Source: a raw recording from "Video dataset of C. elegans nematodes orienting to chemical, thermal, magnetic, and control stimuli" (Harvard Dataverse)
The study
The authors filmed groups of wild-type worms in chemical, thermal or magnetic stimuli and in controls, and tracked animal centroids to compare migration strategies.

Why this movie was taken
It is one of several repeat magnetotaxis assays, not chosen for what it shows. Nominally 20-30 day-1 adult N2 worms were placed together in a droplet at the centre of a 10 cm agar square; they can crawl away only once it is absorbed, at an unrecorded time. Coils apply a 0.65 gauss field; its onset and direction in the image are unknown. There is no fluorescent marker: in this single greyscale view worms are small bright curves that merge when clumped and may leave or re-enter. Only the central ~36 mm is seen (about 56 µm/pixel, inferred). 360 frames, 5 s apart, about 30 min (inferred; no timestamps), so body undulations are not resolved. Background subtraction and dimming of static features also dim worms that stay put and leave dark halos around clumps. Fixed crosses, dark marks and arcs are taken to be plate features, reflections or pen marks of unknown meaning.

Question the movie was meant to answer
How do the worms distribute and move over time in this field, and is there any shared direction of travel?

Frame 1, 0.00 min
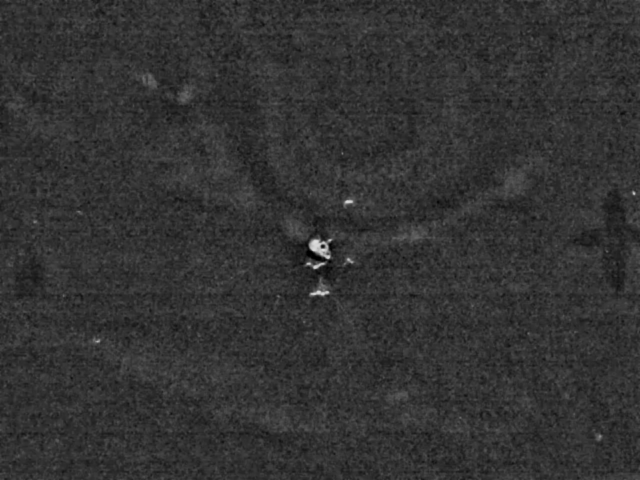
The system is a group of adult C. elegans, each about 1 mm long, starting from one point on bare agar. Each worm crawls by passing dorsoventral bends along its body-wall muscle under motor-neuron control, while sensory neurons bias its reversals, sharp turns and gradual steering. In other studies, worms recently taken off food search locally with frequent reversals, then make longer runs. Earlier work also reported magnetic orientation that depends on the AFD sensory neurons, though others failed to reproduce it. This assay asks whether worms in a roughly Earth-strength field share a heading or simply spread out.

At present, most of the group is probably still gathered at the release point, where bodies merge into a compact bright mass little more than a worm length across, too dense to count. Residual liquid may be holding them by surface tension, and glare from it could add to the brightness. A few worms already lie free: one or two beside the clump, one short curve to one side and others up to about 3 mm away on different sides. So release has probably begun, unless these worms were deposited outside the droplet. A single frame gives positions but no headings, so it cannot yet show any directional preference.

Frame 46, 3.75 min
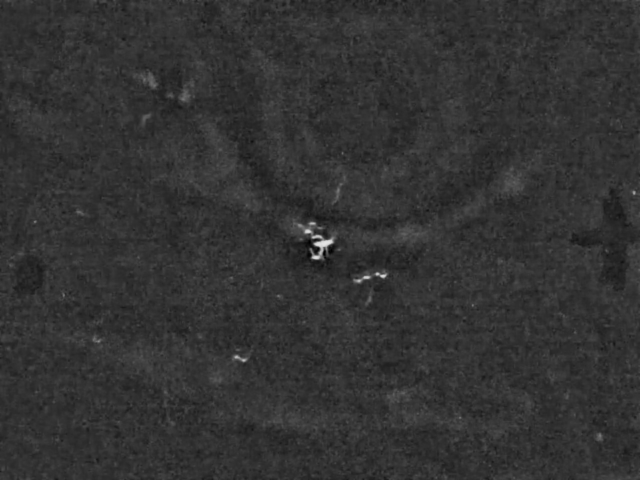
The clump is loosening and worms are leaving in a trickle, so the earlier guess that release had begun holds. Within the first minute, the rounded mass opens into distinguishable, radiating bodies, probably as the last liquid soaks in and surface tension stops packing them together. Many worms still overlap there, held perhaps by residual moisture or by repeated contact and reversal.

The free worms switch individually between runs and reorientation. One leaves at about 80 µm/s for over a minute, then shifts back and forth roughly 9 mm out for close to a minute before going on; if the same animal is followed, it ends about 12 mm away, averaging near 50 µm/s. Others stay within a few millimetres, shifting back and forth. That fits local search with frequent reversals and turns, though 5 s sampling cannot show the manoeuvres themselves. A second worm goes out nearly 5 mm, comes back about 1 mm, then turns outward again to 7–8 mm.

The two farthest worms lie roughly at right angles from the release point, and a small group lingers on another side. No shared heading is evident among these few animals.

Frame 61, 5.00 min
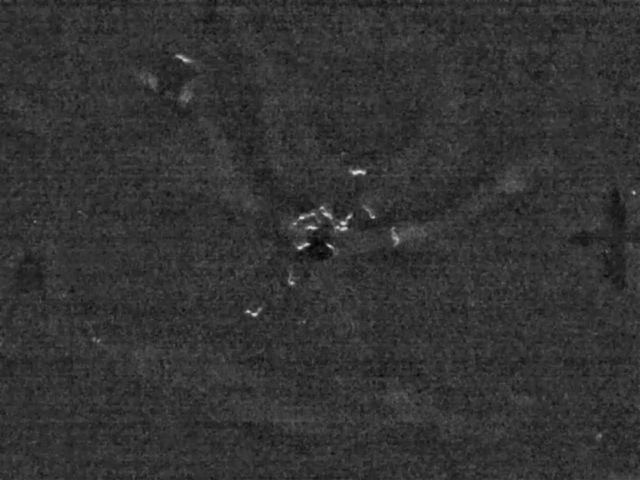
The slow trickle gives way to a burst, and the clump breaks up within about half a minute. Bodies still overlap at about 4.3 min, but by 4.6 min most have separated. About 15 worms can now be picked out, most within a few millimetres of the dark subtraction halo marking the old pile. The suddenness suggests that the last liquid film gave way, freeing worms that were already writhing to push against the agar; mutual contact may also have prompted escape.

Dispersal is not simply outward. The worm 7–8 mm away crawls about 2–3 mm back toward the release point, while the farthest, if it is the same animal, doubles back with little net gain in distance. Such reorientation fits undirected search, with turns interrupting runs.

More freed worms lie on one side of the halo, including a loose arc 1–2 mm away, while others head the opposite way. That skew could reflect where the film broke, so it is not yet evidence of a shared heading.

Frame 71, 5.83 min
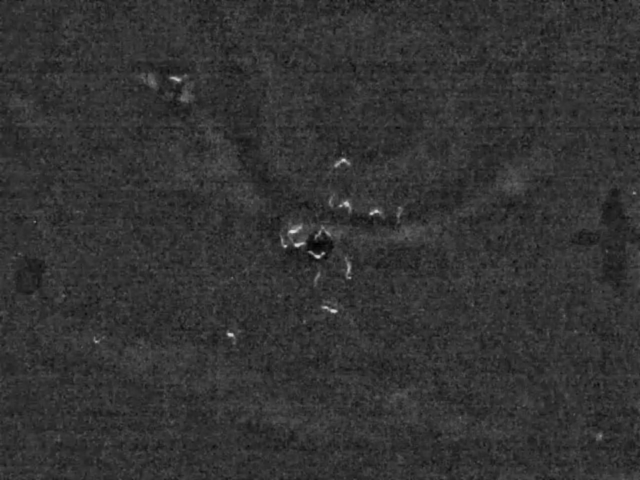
The freed worms are redistributing around the release point by local search, with no movement together in one direction. The loose arc that lay on one side breaks up within about half a minute. By the end, the roughly 15 visible worms lie on all sides of the halo, most still within about 5 mm. This weakens the earlier skew as a sign of a heading and fits a film that opened unevenly.

Headings differ between individuals. One worm runs about 2.7 mm past the release point rather than straight away from it, at about 55 µm/s, while another crawls outward to about 7 mm at nearly 40 µm/s. The most distant worm drifts slightly back. Others linger beside or across the halo, probably from frequent reversals and turns, though residual moisture or contact could contribute.

On another flank, what looked like one worm becomes a branched shape and then two separating bodies, so an overlapping or crossing pair is likely. A weak directional bias could still be hidden in so few short tracks.

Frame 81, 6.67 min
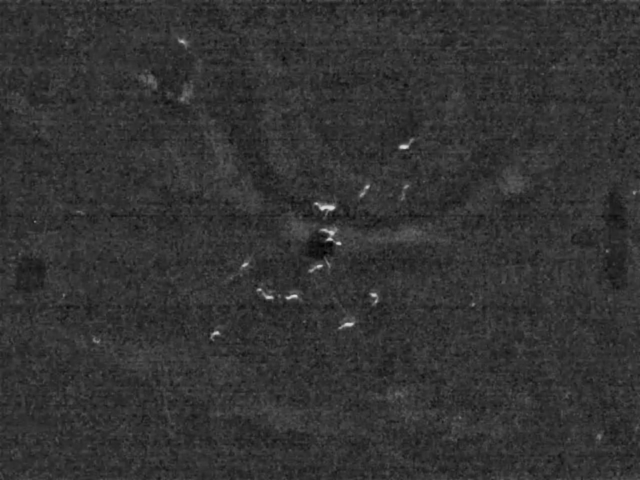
The group is now spreading into two loose streams on roughly opposite sides of the release point, as some worms move from local search into longer runs. On one side, a worm runs steadily at about 70 µm/s and reaches roughly 7 mm out, and two others near it gain about a millimetre. On the opposite side, two worms drift the same way, 1–2 mm apart, after passing close together, and a third peels away from beside the halo. Chance, shared starting conditions or mutual influence could explain such pairing, so it is not evidence of a common cue.

Retention is not over. Several bodies still overlap or cross at the halo, some apparently having come back from beside it, and two or more linger in contact just beyond it. The most distant worm turns outward again and gains about 1.5 mm, so its earlier drift back was temporary. Opposed streams argue against one shared heading, though these few tracks cannot rule out a weak bias.

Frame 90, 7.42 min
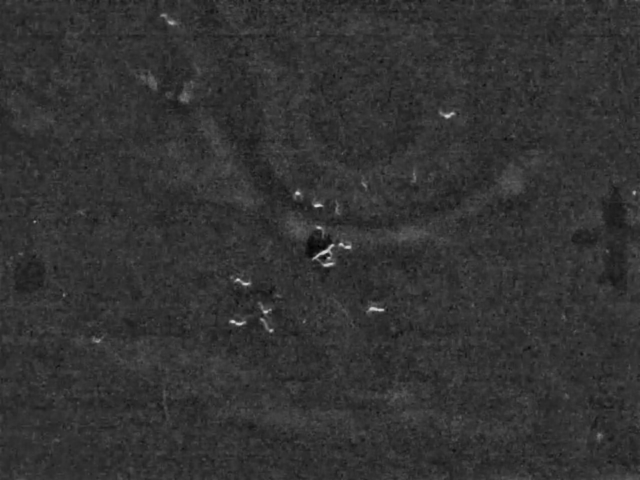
Outward spread is uneven: two worms continue on runs while most others turn and search locally. The leading worm of one stream crawls nearly 3 mm farther at about 65 µm/s, reaching about 10 mm out; the most distant worm also gains about 1.5 mm.

The opposite stream noted earlier stops behaving as one. Its members change course individually, and its outermost worm turns back, so four worms end up loosely grouped instead of advancing together. On another flank, one worm appears to crawl about 3 mm back to the halo, and two beside the halo also re-enter it. There, two bodies lie side by side, then several cross in a knot. Chance encounters during local search, contact, or residual moisture and chemical traces could explain this return. Meanwhile, the touching group just beyond the halo separates into three.

These inward turns and divergent paths favour individual search over a common heading, though a weak magnetic bias remains untested.

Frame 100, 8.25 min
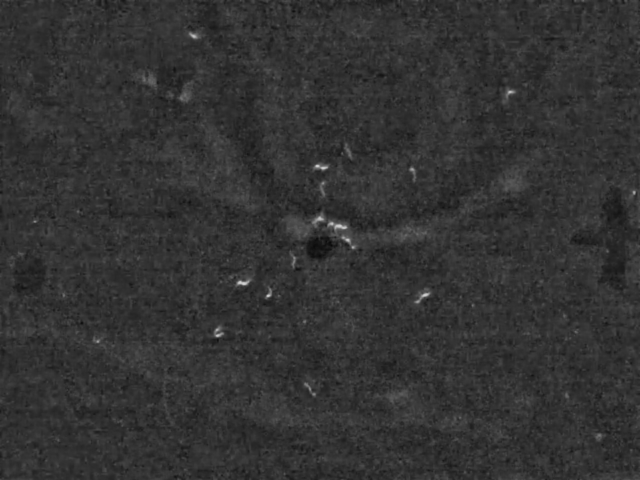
The knot at the release point loosens again: by the end the old pile is empty of bodies and worms line its far edge as separate or barely touching individuals. They escape by different exits. One leaves the opposite edge early, and another body points outward while still touching its neighbours before coming free. Their continued crawling fits temporary contact better than lasting trapping, though residual moisture may slow departure.

Elsewhere, individuals keep switching between runs and reorientation. The leading worm gains about 3.5 mm at 70–75 µm/s, reaching nearly 14 mm out. Another leaves the loose group of four on a different bearing at 85–90 µm/s. Meanwhile the most distant worm returns about 1.5 mm, and one group member crawls about 2 mm outward and then comes back nearly 1 mm, probably by reversing. Another ends tightly bent, possibly in an omega turn. Two worms nearly touch, then part, so proximity need not produce joint travel.

The roughly 15 visible worms still show no shared heading.

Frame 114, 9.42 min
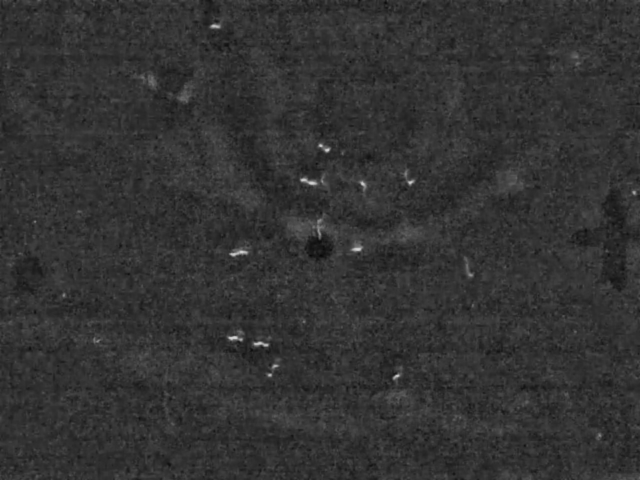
The release-point group is scattering around the far edge of the old pile: by 8.7 min the line has split into separate bodies taking different exits. One crawls sideways to about 4.5 mm, another heads outward, and a third swings back toward the halo before moving about 2 mm away. Only one or two remain at the edge, so contact there was temporary, though the lingering body may still be reversing or sensing residual moisture or chemicals.

Beyond it, runs differ in bearing. The leading worm adds about 3–4 mm, reaching nearly 18 mm, then becomes too faint to follow securely. Another sustains about 70 µm/s but travels largely around the release point, gaining little distance from it. Two members of the loose group move roughly in parallel, at 50–60 µm/s, toward a third that shifts only about 1 mm; chance or contact history could explain this. On the opposite flank, three worms tangle and then part, while a neighbour stays bent nearly in place.

Such varied paths fit individual search with local pauses, not a shared magnetic heading.

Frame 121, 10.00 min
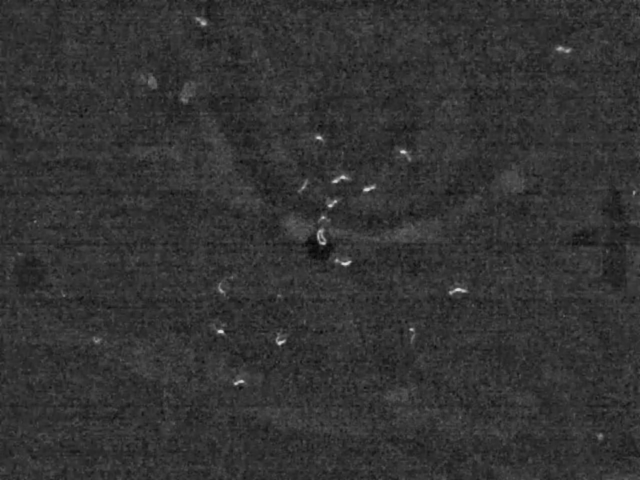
The group is still dominated by individual search, and short-lived pairings dissolve as fast as they form. Of the two worms that recently moved in parallel, one heads nearly 2 mm farther out while the other goes over 1 mm roughly the opposite way and then bends sharply, so they had no lasting common bearing. The third, near them, gains less than a millimetre. A worm on another flank runs at roughly 70 µm/s to finish more than 1 mm closer to the release point.

Worms also return to, or remain at, the old pile. What looked like one body at its edge resolves into two that cross, then form a closed loop. Its outline is about two worm lengths, so intertwined bodies are likelier than one omega turn. Another crawls over 1 mm back toward them, briefly touching a neighbour.

The farthest worm, visible again near 18 mm, gains no distance, so its long outward run has ended. The next farthest goes outward, then backs up about half a millimetre, probably a reversal. No shared magnetic heading emerges.

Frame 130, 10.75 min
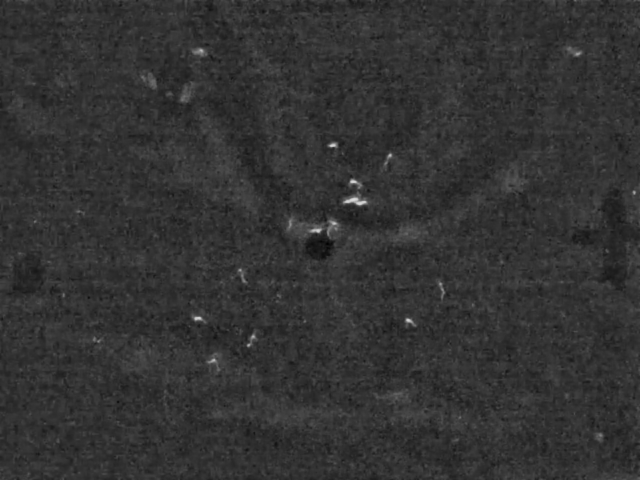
The group contracts somewhat around the release point as individual worms turn inward and collide. The looped pair at the old pile opens out; together with three worms drawn in from farther out, it briefly forms a touching chain about 4 mm long at 10.5 min. Within 10 s the chain breaks: two worms stay side by side with a third beside them, while another that crossed the halo joins those at its far edge. Wild-type N2 worms are not strong aggregators in other work, so chance contact or residual moisture or chemicals may explain this better than sustained attraction.

Farther out, the second-farthest worm runs about 2 mm inward at roughly 100 µm/s, then stalls. The farthest first comes in slightly, then goes back out past its starting point, probably through a reversal. Another worm curls compactly and straightens on a new axis, consistent with an omega turn. On the opposite flank, one worm turns inward while its neighbours drift outward or sideways. Inward movement from several sides gives no shared magnetic heading.

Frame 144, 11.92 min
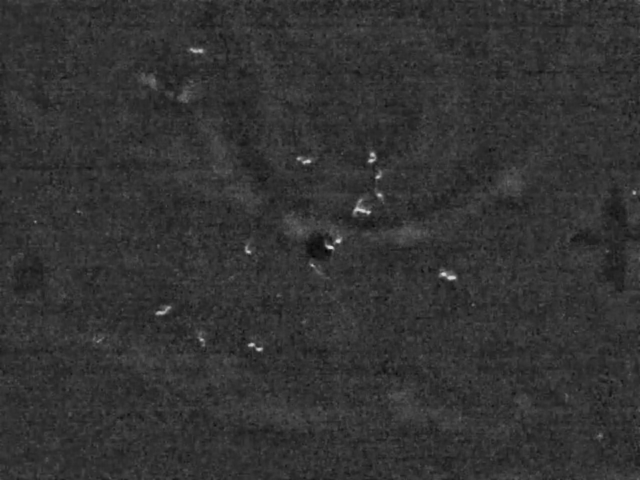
The group splits further between one committed run and continued local search. The farthest worm crawls outward at about 100 µm/s and leaves the view shortly after 11.3 min, so its earlier stop was only a pause; its later heading is lost. The second-farthest stays nearly in place.

Near the old pile, contacts keep reshuffling. A worm from the pile edge crawls about 1.5 mm to its neighbours, briefly completing another touching chain. This breaks within 10 s, leaving a small knot and a loose file of bodies beyond it. Another skirts the halo to its opposite side. Chance encounters or residual moisture or chemicals remain plausible causes.

On another flank, two worms meet and overlap so closely that they can no longer be separated. Elsewhere, one worm goes out about 1 mm and doubles back, probably through a reversal or sharp turn, while its neighbours move outward, inward or back and forth. Such differing paths still favour individual search over a shared magnetic heading.

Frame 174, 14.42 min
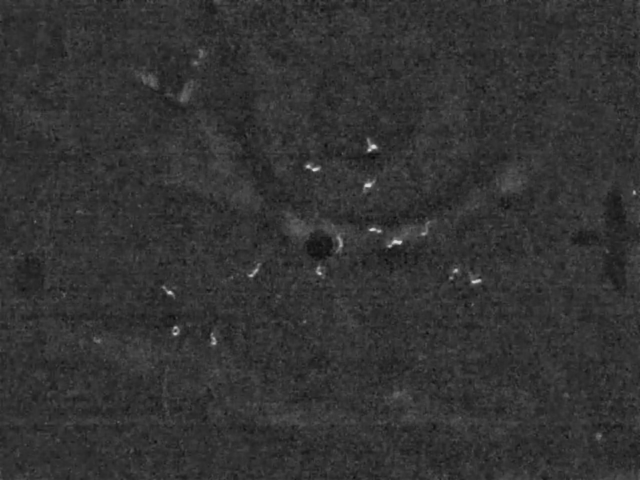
Most of the group now slows down, and does not merely turn more often. Separate worms had typically shifted at about 40–60 µm/s, measured over 10 s, but from about 12 min this falls below 20 µm/s. Over 2.5 min most of the roughly 15 visible worms end within about 1.5 mm of where they began, after paths of only about 1–5 mm; crawling at the earlier pace would have covered about 7 mm. In other studies, local search with frequent turns lasts about 15 minutes after removal from food (PMC4358340). Such turning may contribute, but reversing worms should still shift visibly within 5–10 s, so reduced crawling is needed too. Fatigue after the liquid, a change in the agar or a resting state are guesses.

The small knot beyond the old pile loosens by 12.3 min, and its members spread sideways along with a worm that probably came from the pile edge. One later crawls over 1 mm on a different bearing. The two worms that overlapped on another flank separate, so that contact was temporary too. Elsewhere, one worm goes over 1 mm sideways and returns, another ends in a tight ring, possibly an omega turn, and the remaining distant worm, about 13 mm out, stays nearly in place.

One or two worms still linger at the pile edge. No shared heading appears.

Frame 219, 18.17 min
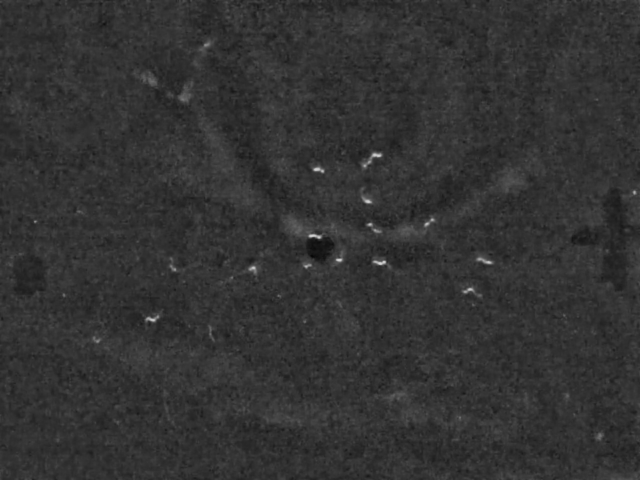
The group has nearly stopped travelling: separate worms typically shift less than about 15 µm/s over 10 s, the lowest so far, and most end within about 1.5 mm of where they began 3.75 min earlier. Their paths add up to only about 1–6 mm, so turns and reversals cannot by themselves account for the lack of progress. They still change posture, so they are not paralysed; slowed crawling or pausing fits better than vigorous local search, though its cause is not visible. The worm about 13 mm out lies almost still until near the end, when it starts to shift again, so it was probably resting, not stuck.

The tightly ringed worm is an exception. It straightens and crawls about 2.6 mm at roughly 65 µm/s, supporting an omega turn before a short run; it then doubles back. On one flank, two worms meet end to end, lie side by side, curl together and finally part about 2 mm. Touch may have prompted their repeated reorientation. Farther beyond the pile, two others come into contact by about 17 min and finish end to end.

The curved outline at the old pile's edge was probably two overlapping worms: it lengthens, then resolves into bodies on different edges. Lingering there fits slow movement or residual cues. No common heading appears.

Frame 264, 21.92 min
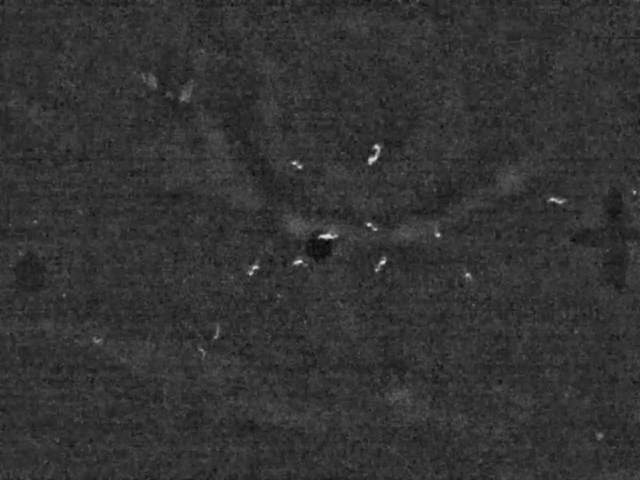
The group is splitting: three worms resume long runs while most of the rest barely travel, so the earlier near-stasis was not a lasting stop for all. One worm leaves its flank at about 95–105 µm/s, lingers at the edge of the view and is lost. On nearly the opposite flank, another runs at 70–85 µm/s on average, faster in stretches, from about 9 to 13–14 mm out, then shifts back and forth. The worm that had lain still 13 mm out swings sideways and inward before heading outward at about 85–100 µm/s and leaving view, so it had only paused. In other studies, longer runs replace local search after prolonged food removal, although only about half of individual worms show a clear switch (PMC12310198), so a staggered change between individuals is plausible.

Nearer the old pile, worms shift around the edge, and a branched outline suggests two overlapping. Beyond it, the two worms lying end to end overlap into one outline by about 19 min. A third crawls into them at about 20 min and is not seen to leave; the outline thickens and brightens, then forms a loop, so this knot probably holds three worms.

The divergent runs give no shared heading, and worms leaving the view bias the remaining sample toward slow ones.

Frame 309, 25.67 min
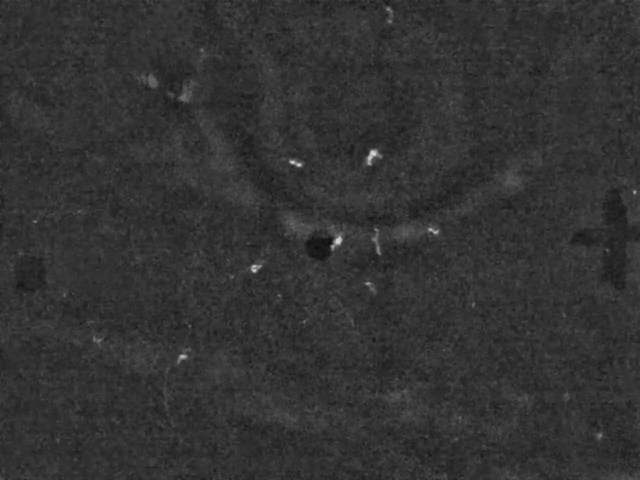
The split between fast dispersers and nearly stationary worms sharpens, as three runners are lost from view on different sides and most others stay put. The worm that had been shifting back and forth 13–14 mm out runs off at nearly 150 µm/s and leaves by about 22.8 min. On another flank, from about 22.5 min, one crawls 11–12 mm in 80 s, nearly 150 µm/s overall and over 180 µm/s in its best minute. Its path curves, so it ends circling the release point at 16–17 mm before disappearing. A third, traceable to the worms lingering about 8 mm out, steps outward, turns, then runs at about 130 µm/s from 11 to about 16 mm before it can no longer be followed. Another worm enters at the edge and lingers; it may be an earlier leaver.

Around the old pile, one worm leaves the edge for over 3 mm, while a thick body, perhaps an overlapping pair, shifts along the edge. Two neighbours converge, line up end to end and overlap. The looped knot keeps changing shape without separating, so that contact is unusually lasting; its cause is unclear. A worm that briefly forms a ring barely relocates.

The curved and divergent paths still show no shared heading.

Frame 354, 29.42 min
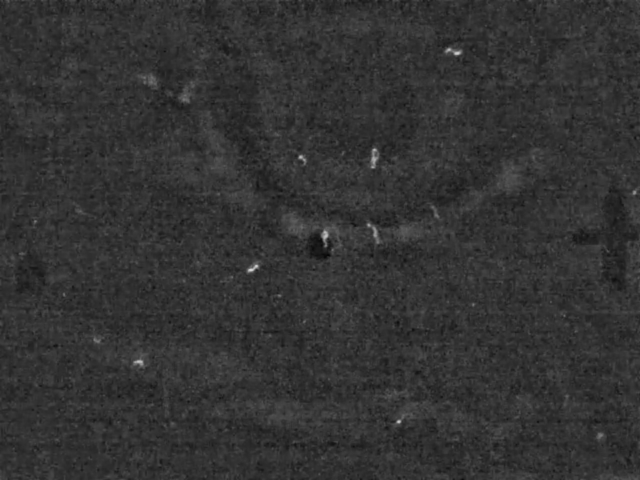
Most of the worms still in view stay nearly in place, and even a committed run now gives way to reorientation. One worm near the old pile, if it is the same animal throughout, runs at 80–95 µm/s from about 4 to 9 mm out by 26.9 min. It then shifts back slightly and edges outward, gaining little more than a millimetre. Another crawls only 2–3 mm on a different bearing, mostly between 27.5 and 28.8 min. A worm entering near where an earlier one left, perhaps the same animal, travels sideways and slightly inward at about 75–95 µm/s before stalling.

Most of the rest change posture with very little crawling, so they seem to be pausing more than searching; the cause is not visible. The looped knot stays together, while the thick body at the pile shifts round the edge and onto the halo. The two neighbours that lined up end to end share one outline that is longer and about twice as bright as a single worm, and neither is seen to leave, so they probably remain overlapped.

Only about nine bodies or contact groups remain visible. Those who left are uncounted, but the visible runs follow individual bearings, not a shared heading; a weak magnetic bias cannot be excluded.

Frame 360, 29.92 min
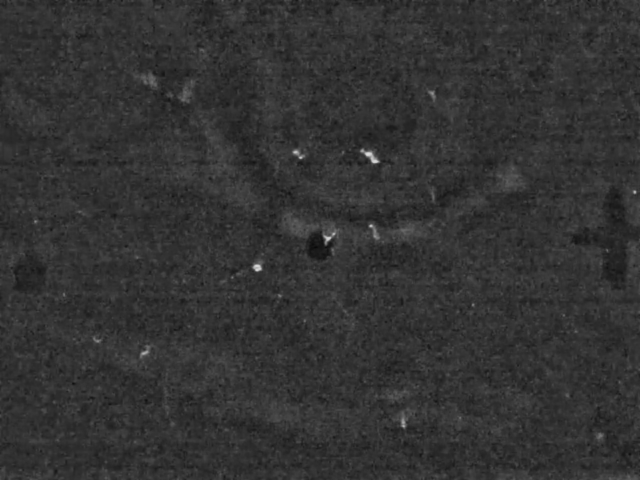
The group ends the recording with most visible worms nearly stationary and one running back toward the release point. That worm, among the farthest still visible, first goes sideways and then curves inward, covering about 3.5 mm at roughly 120 µm/s overall and finishing nearly 3 mm closer before slowing. On the opposite flank, two widely separated worms each shift about half a millimetre or less and then double back, probably through reversals; chance could explain their similar timing.

The looped knot opens into one thick, kinked outline, so the bodies rearrange without clearly parting. The thick body at the old pile becomes branched, supporting the guess of an overlapping pair. A neighbour draws into a compact ball and stays there, perhaps tightly coiled, while the worms overlapping beyond the pile edge barely move.

Over the whole recording, staggered release, early search, a later slowdown of most worms and runs on diverging bearings by a few spread the group without a common heading: minute-long moves of 2 mm or more pointed in all directions. A weak magnetic bias cannot be excluded, because the field's direction and the leavers' fates are unknown.

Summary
Each worm crawls by passing dorsoventral bends along its body, and sensory neurons bias when it reverses, turns or continues a run. Travel by the group is therefore the sum of individual decisions. At 0 min most worms were massed at the release point, probably held by residual liquid. A trickle escaped before a burst at about 4.3–4.6 min left roughly 15 distinguishable worms. They searched locally, crossing, touching and parting around the old pile, while a few made longer runs. One runner left view shortly after 11.3 min. From about 12 min most worms slowed: typical 10 s speeds fell from 40–60 µm/s to about 7–15 µm/s and stayed low, so turning alone does not explain their small net movement. Between 18 and 25 min several worms ran off on different bearings, one covering about 11 mm in a minute. By the end about nine bodies or contact groups remained, mostly nearly stationary. The late runs could fit the known switch from local search to dispersal off food (PMC4358340), but the slowdown of the majority does not, and feeding history was not visible.

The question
The movie answers this partly. It shows the distribution clearly: a clump (0.00 min), worms on several sides of the release point (6.67 and 10.00 min), little further spread (18.17 min) and fewer visible worms, still on several sides (29.92 min). Brief skews and paired streams at 5–7 min dissolved, and later runs diverged or curved. Fifty-three minute-long moves of 2 mm or more showed no preferred heading (mean resultant length 0.12). I therefore saw no shared direction of travel. A weak bias cannot be excluded, because few worms ran far, identities were often lost and leavers went uncounted. Field direction and onset are unknown. A no-field and a sham-current recording released most worms much later, so they were not matched controls, and this movie cannot show whether the field affected the worms.

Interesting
Most worms slowed sharply at about 12 min while a few later ran faster than any before. Runs sustained for 40 s already reached about 90 µm/s in the first minute and about 100 µm/s by 11 min; they reached 100–135 µm/s at 19–23 min and over 180 µm/s once, then fell back to about 95–100 µm/s. Fatigue after the droplet, drying agar, a resting state or food deprivation could contribute. Confidence is high in the slowdown of visible worms, low on cause, and moderate for the fast runs because few were sampled. In one sham recording the few free worms kept crawling late, but they had been released differently. Tracking every worm after timed food removal, with and without a droplet, would test it.

Worms returned to or lingered at the release point until 29.92 min. Moisture, chemical traces, chance search or slowed crawling could explain this. The occupancy is fairly certain, the cause is not. Naive worms could be offered a worm-conditioned spot, a wet blank spot and dry agar, with chemosensory mutants for comparison.

A knot formed when two worms overlapped by about 19 min and a third crawled in at about 20 min; it stayed together to the end, unlike most earlier contacts, which were brief. It could reflect adhesion, touch responses, the general slowdown or, if a male was present, attempted mating. Confidence is high that at least two worms were involved, moderate for three, low on cause. Higher-resolution filming with sex scoring, and touch-insensitive mutants, would help.

